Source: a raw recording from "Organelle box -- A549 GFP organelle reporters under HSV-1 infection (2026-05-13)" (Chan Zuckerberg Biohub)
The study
Live A549 human lung adenocarcinoma cells, each well carrying one GFP-tagged organelle marker, were left uninfected or infected with mCherry-tagged herpes simplex virus 1 (HSV-1) and imaged on a spinning-disk confocal every 3 h. The collection allows different organelles to be compared with and without infection.

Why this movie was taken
It is one of 16 infected fields (well C2, MOI 3) with the MAP4 marker; 8 uninfected fields (well D2) are the control. Top left: GFP-MAP4, marking microtubules, a maximum projection that may not span the whole cell depth. Top right: label-free phase, one plane. Bottom left: the virus's mCherry, which fills infected cells, one plane. Bottom right: Hoechst (DNA), one plane. There are 8 frames, at 0, 3, 6, 9, 12, 15, 18 and 21 h after virus was added; 0.352 µm per pixel. Fluorescence is shown at fixed contrast with gamma 0.7, and the brightest parts can saturate. Bleaching, drift and focus are not corrected. Cells can move, divide or detach unseen between frames. Fields of one well may overlap and are not independent replicates. The field was not chosen for what it shows.

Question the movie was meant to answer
Do the microtubule marker, cell shape, nuclear DNA stain and viral mCherry signal change over 21 h after virus is added, and if so, when and in which cells?

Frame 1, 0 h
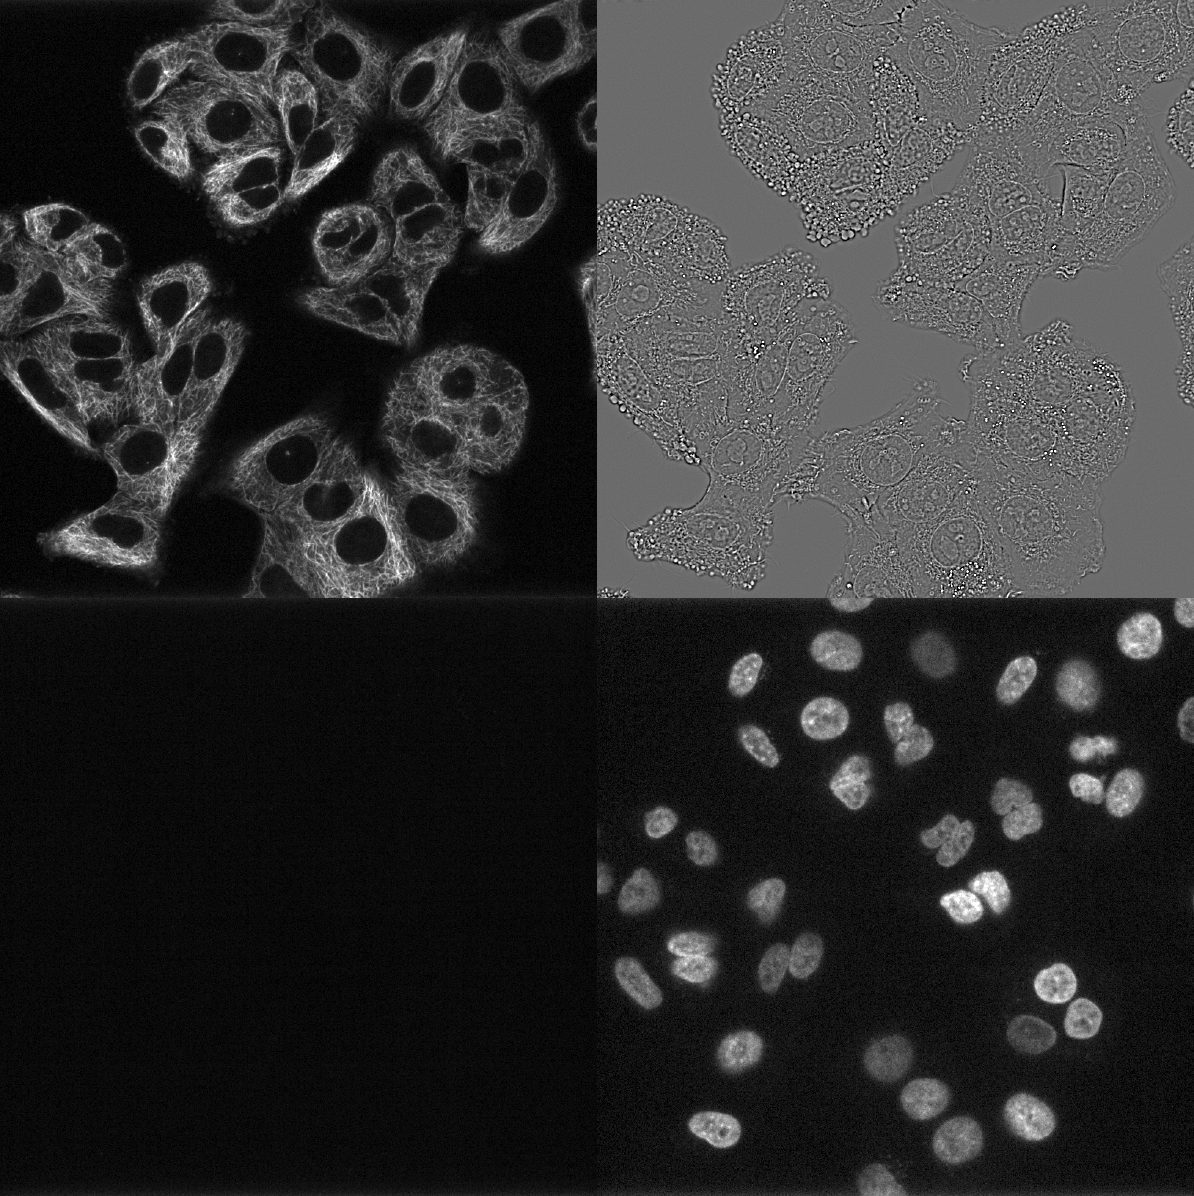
These A549 cells are uncommitted interphase epithelial cells at the start of infection, with their microtubule arrays intact and no detectable viral product. MAP4 binds along microtubules and stabilises them, so its GFP tag outlines the tracks that motors use to carry organelles and that help keep the cell spread. Here the filaments form dense meshes around nuclei that exclude MAP4, and they run out toward the cell edges, in some cells as thick parallel bundles. The cells lie flat in islands, with visible nucleoli, and many bear rounded bodies up to a few micrometres across that bulge from their free margins, probably membrane blebs. Hoechst shows textured chromatin and no clear mitotic figures. Many nuclei are paired or lobed, and one rounded group holds three nuclei, either a trinucleate cell or closely packed neighbours; because this precedes viral expression, it is not evidence of virus-induced fusion.

In other work, incoming HSV-1 capsids ride dynein along microtubules to nuclear pores and release their DNA into the nucleus, where replication compartments displace host chromatin; microtubules are later reorganised and cells round up. The experiment asks whether and when such changes follow here. The absence of mCherry fits virus just added, before reporter expression; it cannot show which cells have already taken up particles.

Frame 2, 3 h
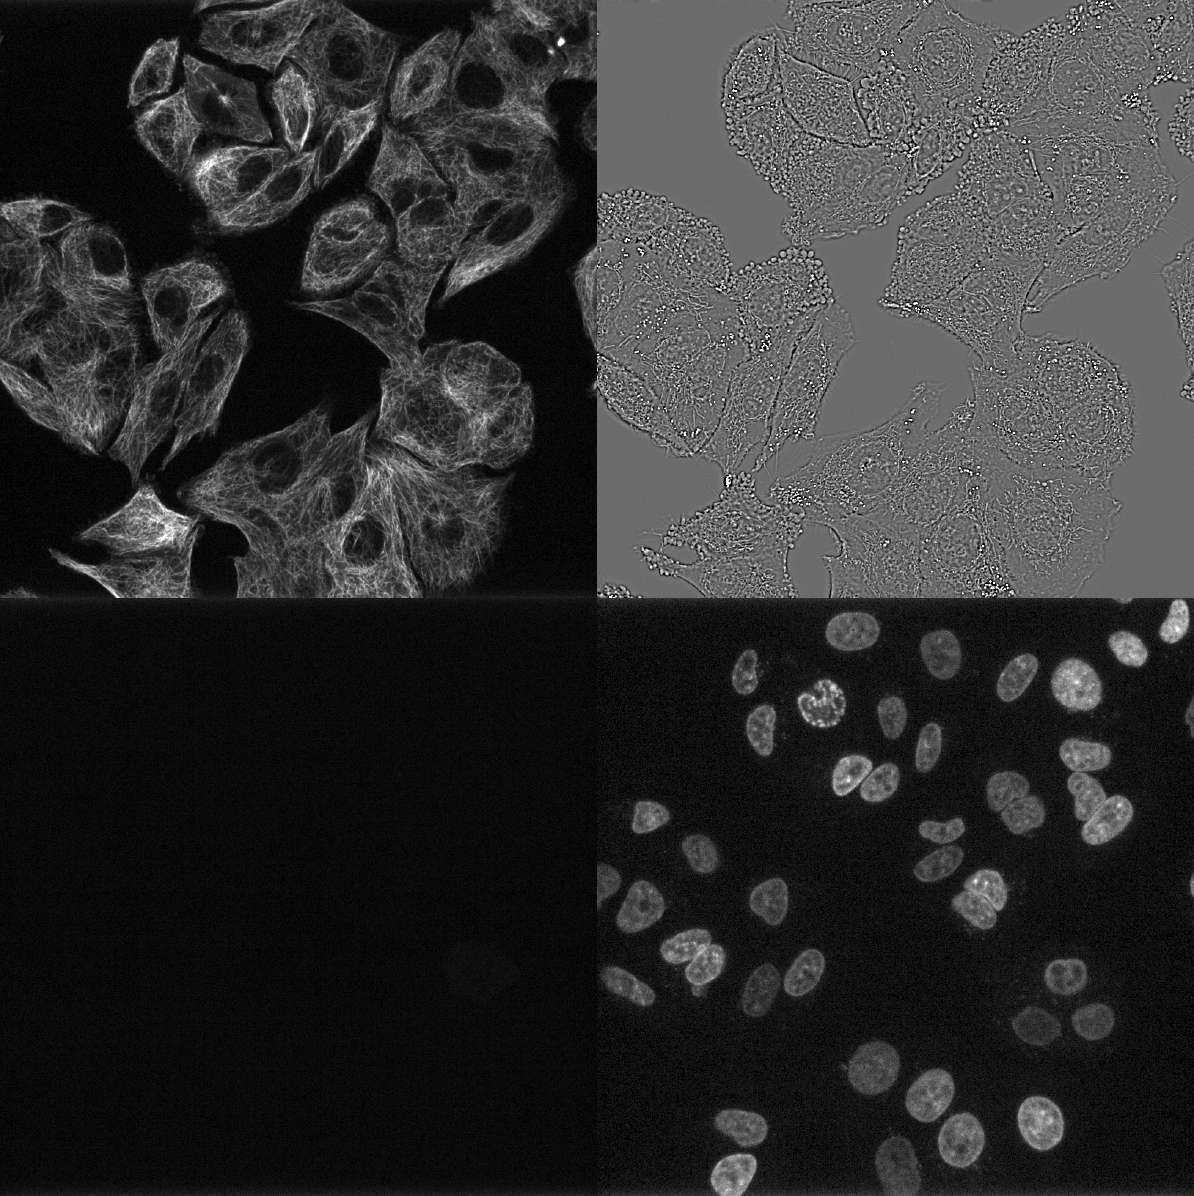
Two cells are probably beginning to express the viral genome, while the population as a whole still runs its normal programmes. Very faint mCherry fills one cell in the rounded cluster on the right, and fainter signal, just above background, fills a small cell at the outer edge of the upper-left island. In the cluster the reporter surrounds only one of the three nuclei, so these are more likely adjoining cells than one trinucleate cell.

Elsewhere cells continue to cycle. In the upper-left island a nucleus without detectable mCherry has condensed into beaded chromatin, and its cell shows a bright MAP4 aster against dimmer surroundings, fitting prophase. Near the upper-right corner, paired bright MAP4 spots between two nuclei resemble a midbody, probably from a division since 0 h.

The microtubules remain filamentous, and many cells have spread or shifted. Filaments now cross over nuclei, though a change in sampled depth could contribute. Uninfected cells also spread over these three hours and their nuclear shadows partly fill in, so neither change points to HSV-1.

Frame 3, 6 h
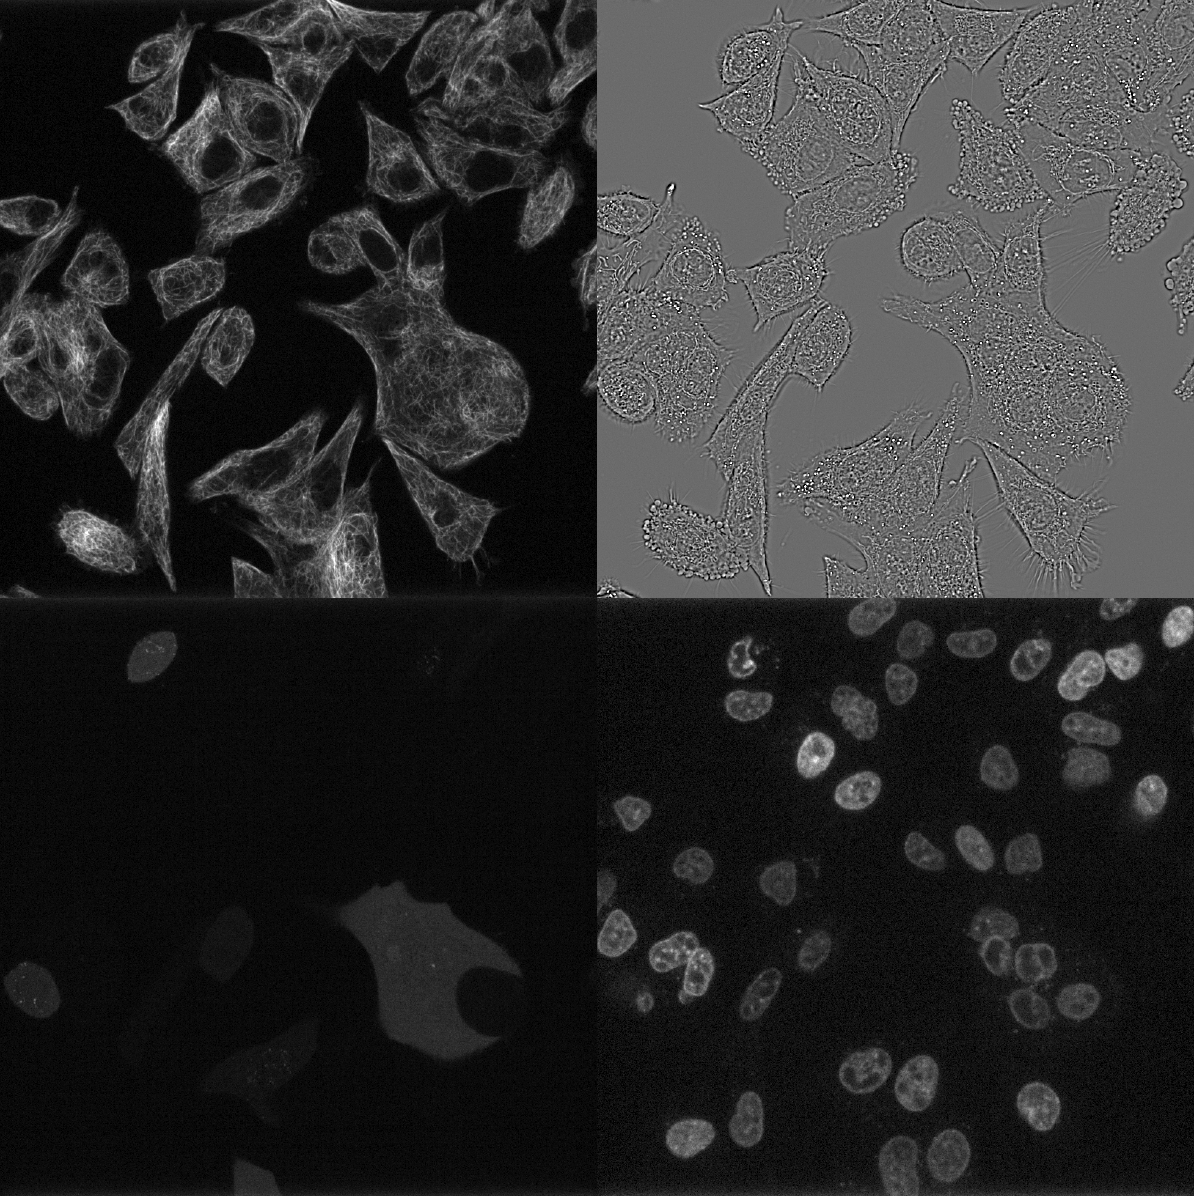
Viral gene expression has spread, and HSV-1 is probably fusing cells. The weakly mCherry-positive cell in the right-hand cluster at 3 h now appears to share its brighter reporter with neighbours: even signal surrounds four nuclei, and MAP4 filaments run between the former triangular cell and the cluster without a clear boundary. One adjoining cell, with its own nucleus, stays close to background, so not every neighbour has joined. In other work, the viral entry glycoproteins, once made and placed on an infected cell's surface, can drive such fusion.

Genome replication has probably begun in the earliest cells. Three of the syncytium's nuclei already have dark hollows edged by chromatin, and several other positive cells show similar hollows or fine mCherry puncta over the nucleus. The small upper-left cell that led at 3 h is rounded and bright, with DNA in clumps and a rim; this could be early marginated chromatin or damage. Most other nuclei keep their texture.

Islands have opened as cells narrowed and retracted, leaving fine retraction fibres, while microtubules stay filamentous. Cells without detectable mCherry also retract. Uninfected fields keep spreading over the same hours, so general culture stress is unlikely; infection ahead of its reporter, or signals from neighbours, fit better.

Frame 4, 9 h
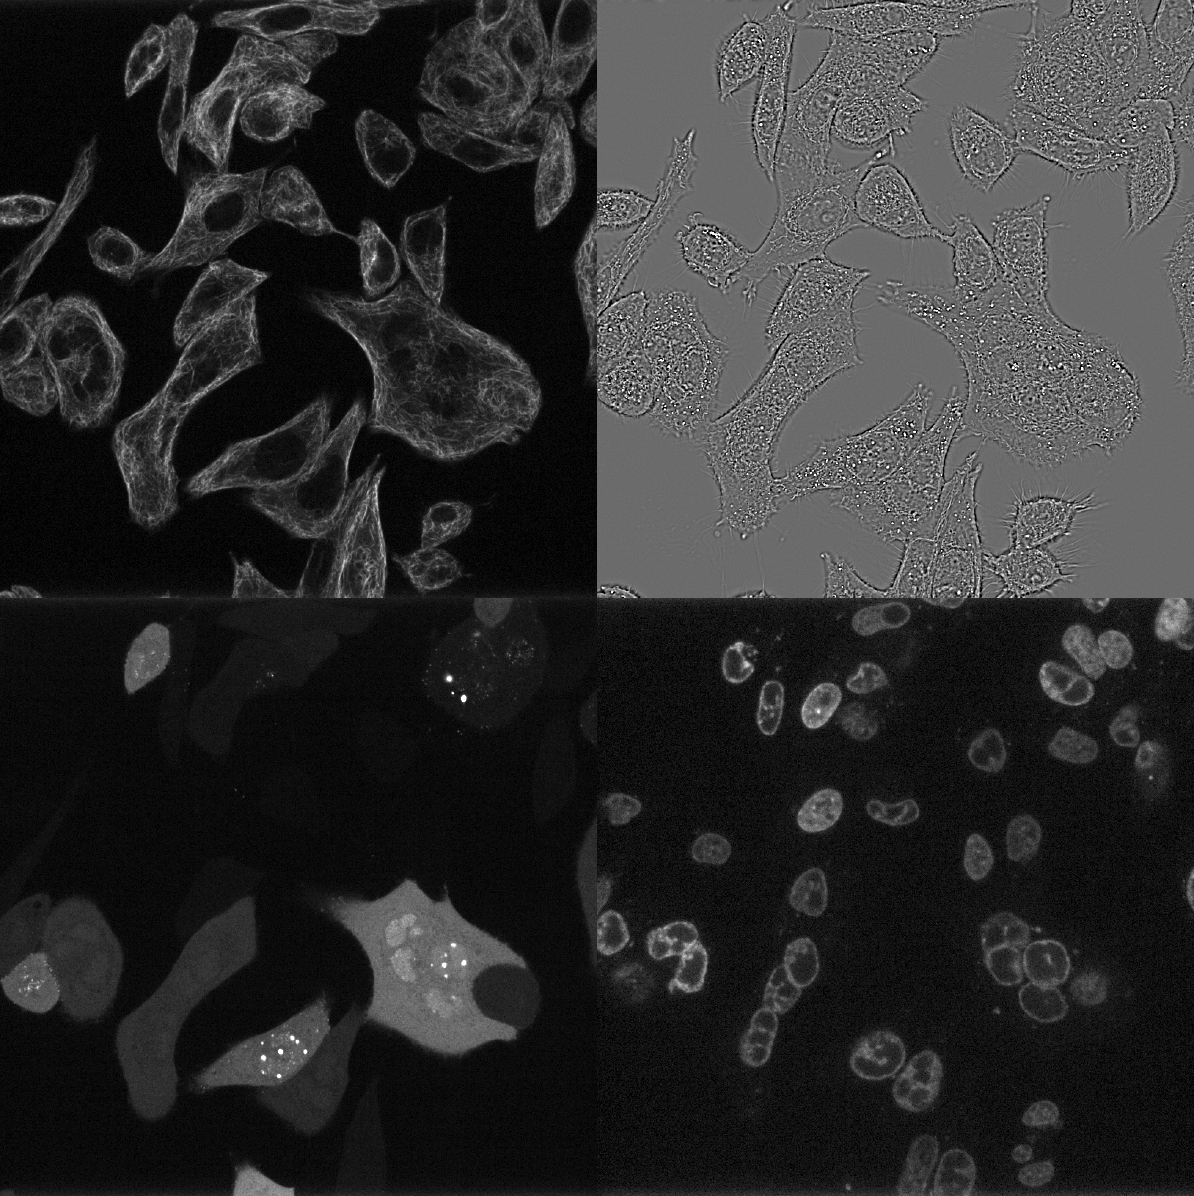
The infection has moved on to what is probably widespread genome replication. In the syncytium, all four nuclei now have host chromatin pushed into thin rims and strands, and mCherry concentrates in lobed areas or bright foci inside them. Known HSV-1 replication compartments displace chromatin this way; the foci could be sites of viral assembly or aggregated reporter. Similar hollowing appears in many other positive and even very faint cells. The small upper-left cell has brightened and stayed attached, so its rim-like DNA reflects marginated chromatin rather than death.

Fusion probably continues. The spindle and oval cells on the left now share even mCherry around a chain of nuclei. In the upper-right island, one sharply bounded mCherry territory encloses a hollow nucleus with large foci and two nuclei that keep dense chromatin, as if an infected cell had just merged with less advanced neighbours. The first syncytium's neighbour is now positive itself, at about a fifth of the syncytium's level, so the two have not mixed. MAP4 filaments have thinned in the middle of the syncytium and remain denser at its margin, suggesting microtubule reorganisation rather than wholesale loss.

The triangular cell at lower right is replaced by two small cells with almost no mCherry, probably daughters, and a blebbing negative cell at lower left has left the field or detached.

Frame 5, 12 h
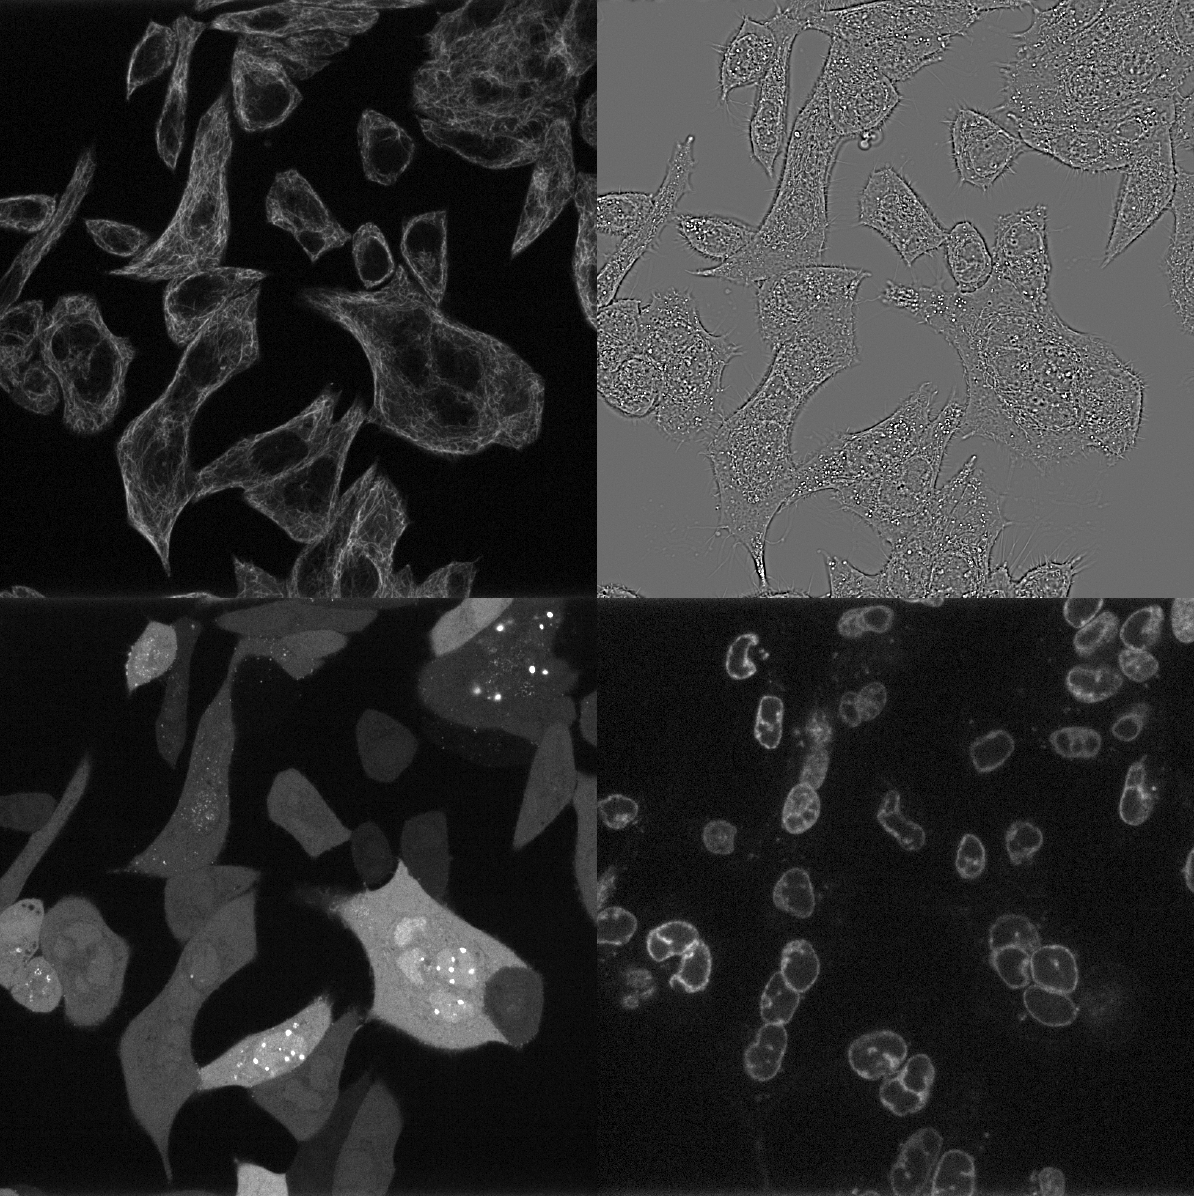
Infection now reaches almost every cell in the field. Cells that were faint or dark at 9 h, including the isolated ones near the centre, carry clear mCherry, and more nuclei have become hollow Hoechst rims. Since many of the faint cells were already hollow at 9 h, their reporter probably lagged behind genome replication. Most are therefore likely slower starters from the original inoculum, although secondary spread is possible.

Fusion probably widens. In the upper-left island, a previously near-dark cell and its weakly positive neighbour now appear as one elongated cell with even mCherry and a chain of three nuclei; the lowest has coarse chromatin with dark holes, while the other two are too blurred in this plane to stage. In the upper-right island, MAP4 outlines between cells have faded into one wavy mesh and the shared mCherry now surrounds four nuclei, so the syncytium there has probably taken in another neighbour. The first syncytium still has not merged with its dim neighbour.

Filaments persist even in the brightest infected cells, and the cells stay spread, so microtubules are being rearranged without wholesale collapse or rounding.

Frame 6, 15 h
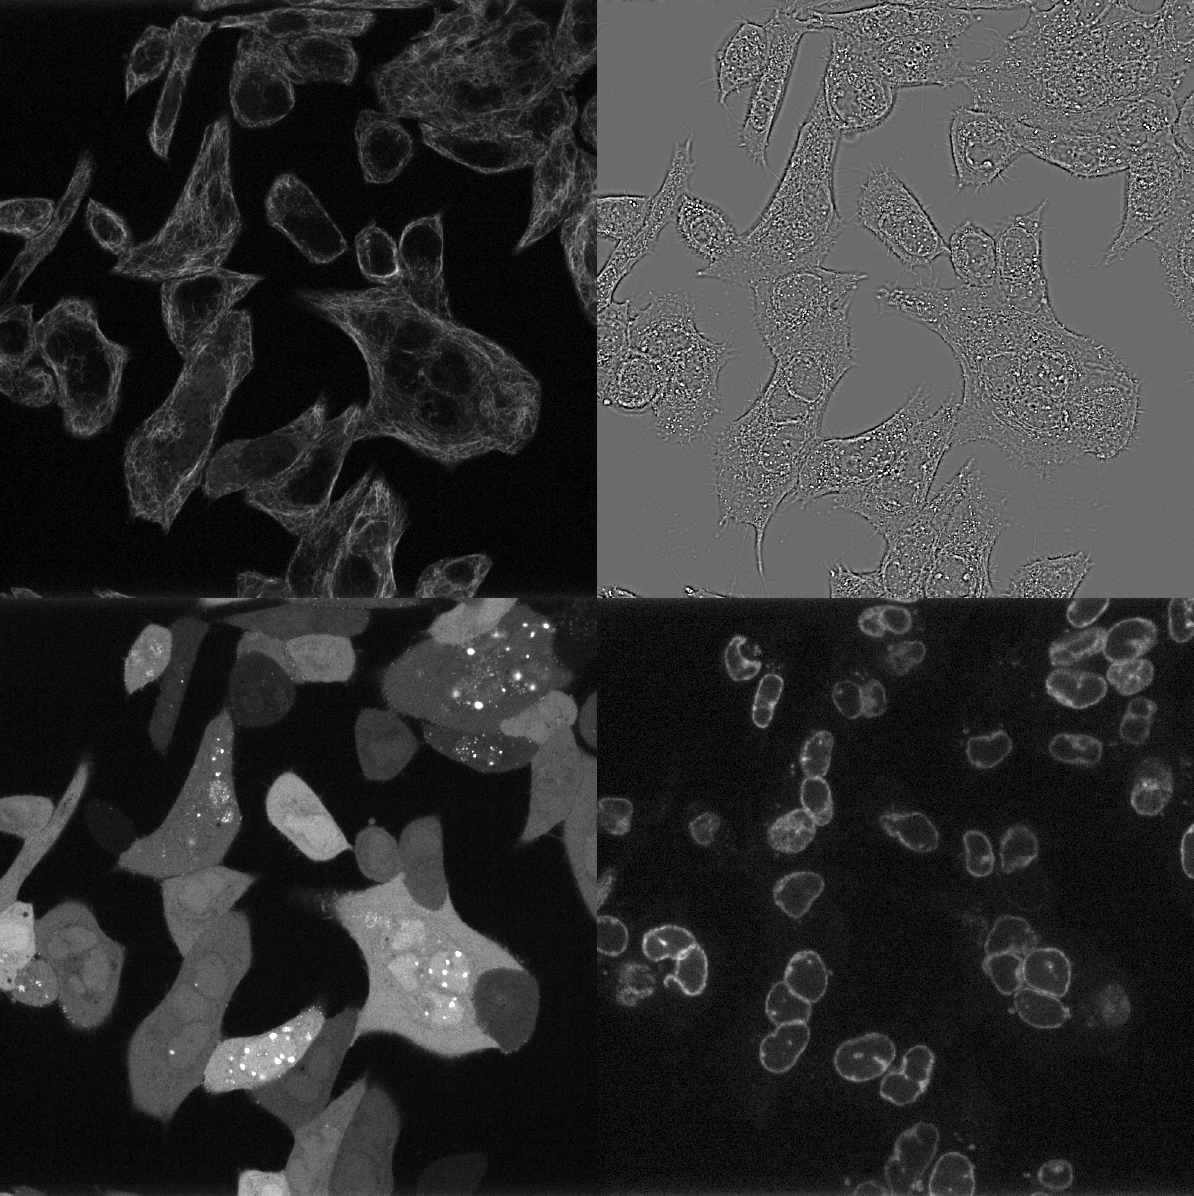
Late infection is now remodelling the microtubules themselves. The isolated central cell, moderately mCherry-positive at 12 h, has brightened sharply, lost its angular corners, and replaced most of its MAP4 mesh with haze and a peripheral rim. The bright, focus-filled cell below, and the spindle-oval fused cell beside it, show similar loss of central filaments. This qualifies my 12 h view that filaments persist even in the brightest cells. MAP4 may be coming off polymer, or microtubules disassembling; altered sampling depth could contribute. Reporter level does not set the response alone, since the equally bright first syncytium keeps marginal bundles.

In the fused upper-left cell, new mCherry foci appear largely within nuclei whose chromatin now forms clear rims, probably as late viral proteins accumulate there. Foci also multiply in the upper-right syncytium, while its lower neighbour keeps a distinct reporter level, so fusion there is incomplete.

A rounded upper-left cell becomes faintly positive, whereas a small cell beside the fused one remains nearly dark. Cells remain attached, without general rounding.

